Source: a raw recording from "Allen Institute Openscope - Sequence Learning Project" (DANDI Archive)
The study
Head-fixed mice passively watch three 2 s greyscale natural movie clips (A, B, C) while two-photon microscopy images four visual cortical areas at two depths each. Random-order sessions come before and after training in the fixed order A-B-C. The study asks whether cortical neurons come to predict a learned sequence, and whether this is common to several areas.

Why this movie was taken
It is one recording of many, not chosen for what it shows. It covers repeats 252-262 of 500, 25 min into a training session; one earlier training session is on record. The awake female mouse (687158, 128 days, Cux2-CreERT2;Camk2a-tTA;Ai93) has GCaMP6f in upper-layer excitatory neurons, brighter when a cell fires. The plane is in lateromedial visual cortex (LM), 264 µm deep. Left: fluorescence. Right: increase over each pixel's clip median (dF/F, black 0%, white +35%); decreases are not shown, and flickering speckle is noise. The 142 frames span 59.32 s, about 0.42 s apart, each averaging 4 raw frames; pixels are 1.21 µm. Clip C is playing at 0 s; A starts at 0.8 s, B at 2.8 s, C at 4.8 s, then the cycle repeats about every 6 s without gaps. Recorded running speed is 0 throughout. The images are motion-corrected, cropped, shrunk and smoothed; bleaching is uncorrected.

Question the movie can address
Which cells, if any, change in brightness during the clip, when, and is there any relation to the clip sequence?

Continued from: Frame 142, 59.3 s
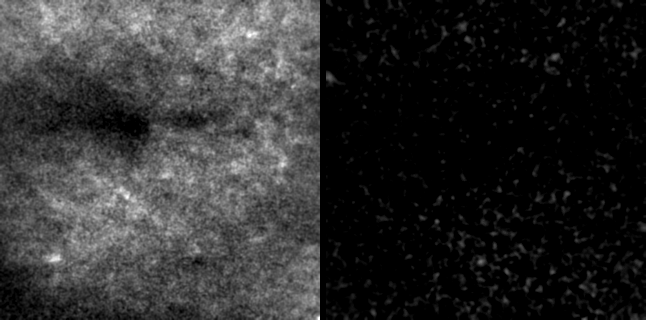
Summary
In LM, excitatory neurons combine visual input with local and state-related input, and spikes let in calcium that brightens GCaMP6f and then clears over about a second. Over ten A-B-C cycles these cells fired sparsely, in brief bursts passed from cell to cell, and no cell fired in every cycle. Some nevertheless returned at nearly the same moment of a clip. One cell rose 0.1-0.5 s into A in six of ten cycles (1.3, 7.1, 37.0, 43.3, 49.2, 55.1 s), a vessel-edge cell 0.7-1.3 s into A in four (32.0, 43.8, 49.6, 56.0 s), and a vessel-side cell in mid-C in four (0.0, 5.5, 35.8, 53.8 s). Each also rose at least weakly in another clip. Others fired without clip preference, one in C, A and B (0.0, 56.0, 58.1 s). The diffuse background, mostly neuropil, rose around A's onset and sank late in A in every cycle. In V1, too, neuropil responses are more reliable than those of neighbouring somata [PMC5519560], and natural-movie responses are sparse episodes, stable in time but variable across trials and in gain across weeks [PMC8397750].

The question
Yes, in part. Individual cells brighten for one to three frames, and activity is related to the sequence. Strong local rises were most frequent in the first 1.5 s of A. Background fluorescence averaged 1.5% above its median early in A and 1.4% below it late in A and early in B, with the same sign in all ten cycles. The same rise and fall in A appeared in this mouse's training clip a day earlier (7 of 9 A clips) and in its random-order session four days later (10 of 11), where A could not be predicted, so it is mainly a visual response to A. The single-cell repeats were picked out afterwards and are unreliable, so each is a candidate. One cell fired 1.4-1.7 s into C, strongly at 42.5 s and weakly at 6.3, 30.3, 48.4 and 54.7 s; late-C images could drive this as well as anticipation of A. Late C was otherwise quiet at 24.0, 30.7 and 36.6 s. Prediction is neither shown nor excluded.

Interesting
1. Neighbouring cells took turns firing from about 46 to 49.6 s, and neighbours rose together at 58.1 s. One of them is the recurring early-A cell, so cells with different clip timing sit side by side. Shared input or local excitation could do this. I am moderately sure of the clustering. Segmenting cells and testing trial-to-trial correlation against distance over all 500 repeats would check it.

2. A thin oblique process brightened at 16.4 s, with separate rises at its ends. The lower end rose first, at 16.0 s, with a darker centre, and the upper stretch fired without it at 22.7 s, so separate cells along a process are more likely than one dendritic event. My confidence is moderate. Fast volumetric imaging with sparse labelling would trace it.

3. The background dipped repeatedly, without running. The dips came mainly late in A, the tissue's fine structure matched its average equally well in and out of them, and they scaled with local fluorescence rather than adding a constant, so shared neuropil activity is more likely than axial movement or screen light. Arousal and blood volume could still contribute. Pupil records and a calcium-insensitive label would separate these.

